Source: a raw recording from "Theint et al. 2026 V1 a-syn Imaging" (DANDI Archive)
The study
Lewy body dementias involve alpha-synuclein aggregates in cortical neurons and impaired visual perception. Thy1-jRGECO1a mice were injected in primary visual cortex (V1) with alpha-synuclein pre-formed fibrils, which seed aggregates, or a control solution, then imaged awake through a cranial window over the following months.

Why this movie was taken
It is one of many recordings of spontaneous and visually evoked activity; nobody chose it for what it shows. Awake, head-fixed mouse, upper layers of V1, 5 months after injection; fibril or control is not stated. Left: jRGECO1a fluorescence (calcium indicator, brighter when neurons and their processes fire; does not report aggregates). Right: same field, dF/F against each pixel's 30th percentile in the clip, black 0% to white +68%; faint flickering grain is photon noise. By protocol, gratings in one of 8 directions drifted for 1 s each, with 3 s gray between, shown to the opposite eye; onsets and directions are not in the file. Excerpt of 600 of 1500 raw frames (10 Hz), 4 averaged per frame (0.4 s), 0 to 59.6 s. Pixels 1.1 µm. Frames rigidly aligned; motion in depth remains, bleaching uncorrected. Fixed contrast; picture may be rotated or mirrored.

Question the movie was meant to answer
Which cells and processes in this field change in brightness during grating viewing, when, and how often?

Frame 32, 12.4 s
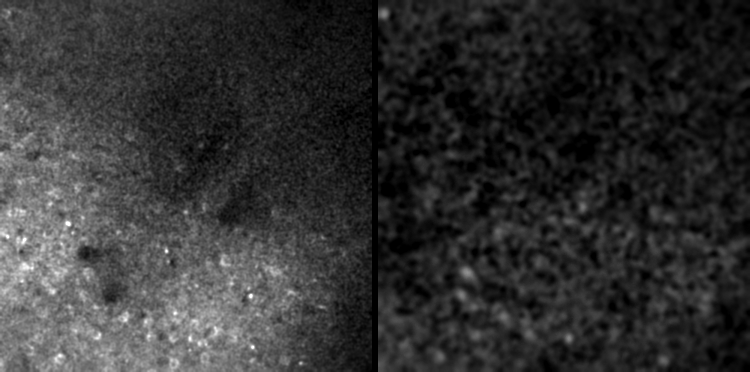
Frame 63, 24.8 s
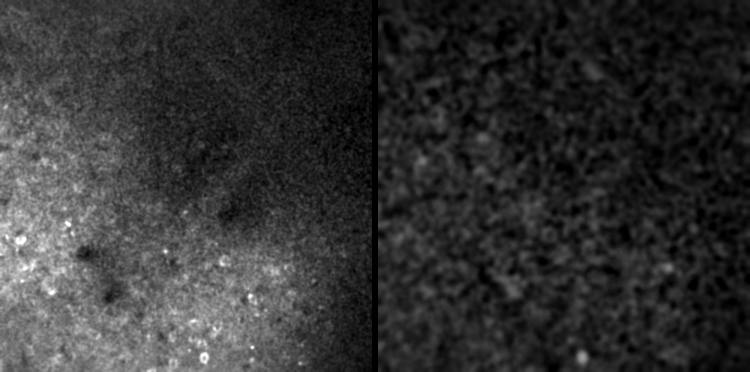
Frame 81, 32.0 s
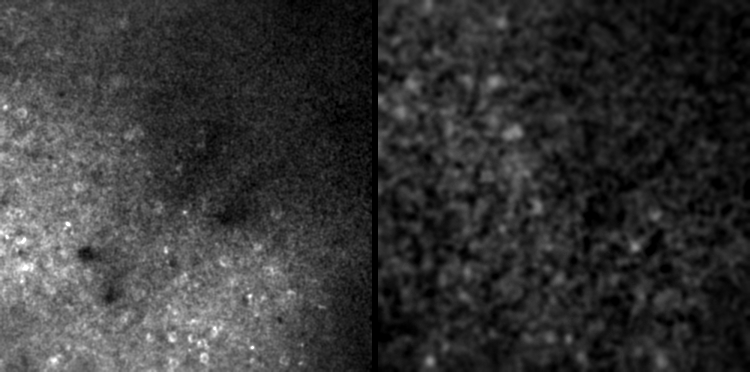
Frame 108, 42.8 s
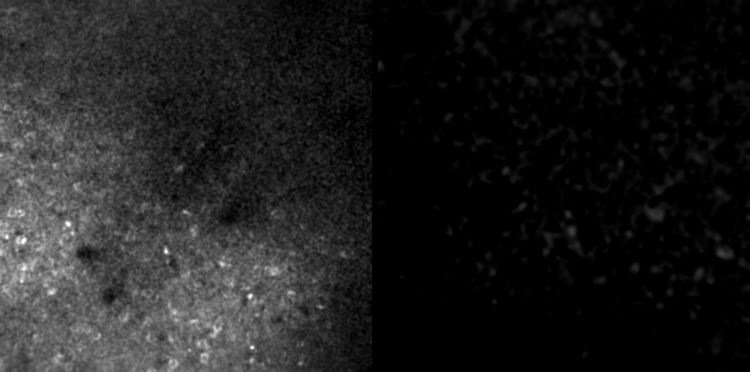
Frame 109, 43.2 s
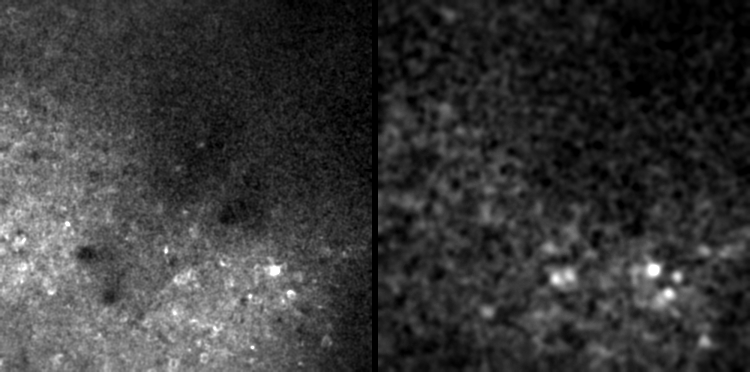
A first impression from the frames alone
Patches of neuropil that lead the recovery seem to return after 32 s, like the tuned somata. Seen: which patch rises first differs between cycles. The upper left is raised while the rest stays low at 6.8, 18.4, 23.6, 38.8, 50.8 and 55.6 s; these form three pairs about 32 s apart (6.8/38.8, 18.4/50.8, 23.6/55.6). The lower right and its somata rise at 11.6 s and again at 43.2 s. At 50.8 and 55.6 s the patch ends along a diagonal border. Inference: local neuropil may carry a preference for particular stimuli at a scale of 100 µm or more, in a fixed order of eight directions. Known: mouse V1 lacks orderly orientation columns, so a stimulus-dependent patch would be notable; retinotopy, local attention-like gain or a tilt of the brain are alternatives.

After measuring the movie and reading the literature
Local activity patches are real; 32-s return unproven
Large patches of visual-cortex tissue do brighten or recover separately from their surroundings, but in this one-minute clip they do not demonstrably come back after 32 s, although the individual cells do.

The deciding test, aligning the whole recording to stimulus direction, cannot be run: the clip holds fewer than two rounds of eight gratings and no stimulus log. What could be run mostly came out against the proposed 32-s return.

In this awake mouse V1 neuropil rises and falls every 4 s with the grating cycle. Parts of the field do differ. With somata masked, the upper left is mostly 4 to 10% above its median at 50.8 s while the lower right is 8 to 11% below; at 55.6 s the upper left is mostly 9 to 16% up and the lower right flat. Two disjoint pixel sets agree (r = 0.987). These are 2 of 8 named moments; the others are ordinary fluctuations (|z| 0.45 to 1.63).

Could processing have made them? There is no projection. Averaging four frames blurs timing to 0.4 s but makes no patch. I used the fluorescence panel, not the baseline-divided one. Depth motion is not fully excluded: shift and structure are normal at both patches and four static spots hold during global dips, but the test inside the patch is inconclusive. The excerpt leaves only seven cycle pairs 32 s apart, so chance pairing is easy.

One of four named pairs matches as a map (23.6/55.6 s, r = 0.57); the others do not, and 50.8 s best resembles 58.8 s. None of 5 strong events here, or of 24 in five grating movies, has another 32 s away; two also occur without gratings. None of four other grating movies passes the shuffle test. For the idea, the upper-left minus lower-right trace has its highest autocorrelation at 32 s, even without the late patches; shuffle p is about 0.07, or 0.3 for whole-frame maps.

The test works: somata repeat at 32 s in this clip (p < 0.002) and in 3 of 4 other grating movies, suggesting a fixed stimulus order (inference). Injected 4% maps were always found, 2% maps in 30% of runs. A large stimulus-locked patch map is unlikely here; a small one stays open.

A steadier feature is timing: upper tissue leads lower-left tissue by 0.1 to 0.35 s, top-first in 12 of 15 cycles, though only 0.08 s by cross-correlation and stable in 2 of 5 movies. Cycle-to-cycle state effects added to this are my preferred account, but their cause is untested.

PMC5519560 describes grating-driven, broadly coherent, state-dependent V1 neuropil; only the single-cycle patches are left as new. The source paper could not be opened.

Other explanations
1) Stimulus-specific regional preference (original reading), about 25%. For: 32-s autocorrelation peak, robust to dropping the late patches; tile p about 0.07; 1 good pair. Against: 3 of 4 pairs fail; 0 of 5 strong events repeats; 0 of 4 other grating movies; a 4%-s.d. map would have been found. Effects of about 2% are not excluded. The deciding test, aligning all 1500 frames to stimulus direction, cannot be run: only 600 frames and no stimulus log.
2) Fixed timing difference alone, about 10%. Against: strong maps remain after the phase mean is removed (residual s.d. 0.047 and 0.042 against a median of 0.018). Raster timing is at most 0.1 s (inference).
3) Tilt, depth motion, light or absorption, about 10%. Against: at 50.8 and 55.6 s residual shifts are at most 0.3 px and structure correlation is normal (z 0 to 1); in global dips surroundings fall 10-13% while the excess of 4 of 4 usable (unclipped or almost unclipped) static spots changes +1 to +4%. For: fine structure scales with background (slopes 0.66-0.94); lower-right structure correlation falls to z = -3.1 at 43.2 s and correlates -0.45 with the global signal, though firing somata also do that. The local test in the upper-left patch is inconclusive: 4 spots, excess -2% +/- 7% with surround +9%. No depth stack.
4) Choosing pairs from still frames explains the failing pairs.

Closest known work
PMC5519560 (opened, passages), the nearest: mouse V1 L2/3 neuropil responds reliably to gratings, is coherent to at least 200 µm, more heterogeneous in quiet wakefulness, and patches of about 15 µm discriminate direction. Same: grating-driven neuropil, state-dependent heterogeneity. Differs: two directions, GCaMP6s/OGB. Left as new: only the description of single-cycle patches up to about half of a 410 µm field; no demonstrated tuning.
PMC4974656 (opened, passages): weak clustering of pyramidal-cell tuning, length constant about 38-40 µm, no regular map seen. Differs: somata, smaller scale.
PMC5078743 (not opened): weak minicolumn-scale orientation clustering.
PMC10409754 (not opened): grating edges induce orientation columns in mouse superior colliculus; a lead for a screen-edge account.
PMC5370321 (not opened): retinotopically biased colour responses in V1.

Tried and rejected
- Raw tile lag correlations peak at most multiples of 4 s; not informative without removing the cycle-phase mean.
- Residual lag peaks at 32.4-33.2 s, matched by 43.2 s.
- Travelling wave: upper-left recovery spreads down within 0.4-0.8 s at 50.4-51.6 s, lower right first elsewhere; too coarse at 0.4 s a frame.
- Static spots clipped in 11-36% of pixels, discarded as optics control; local version inconclusive.
- Lead map as a lasting property of the tissue at 3 and 5 months: fields do not register.
- Late patches as sole source of the 32-s autocorrelation peak: rejected, the peak survives their removal.

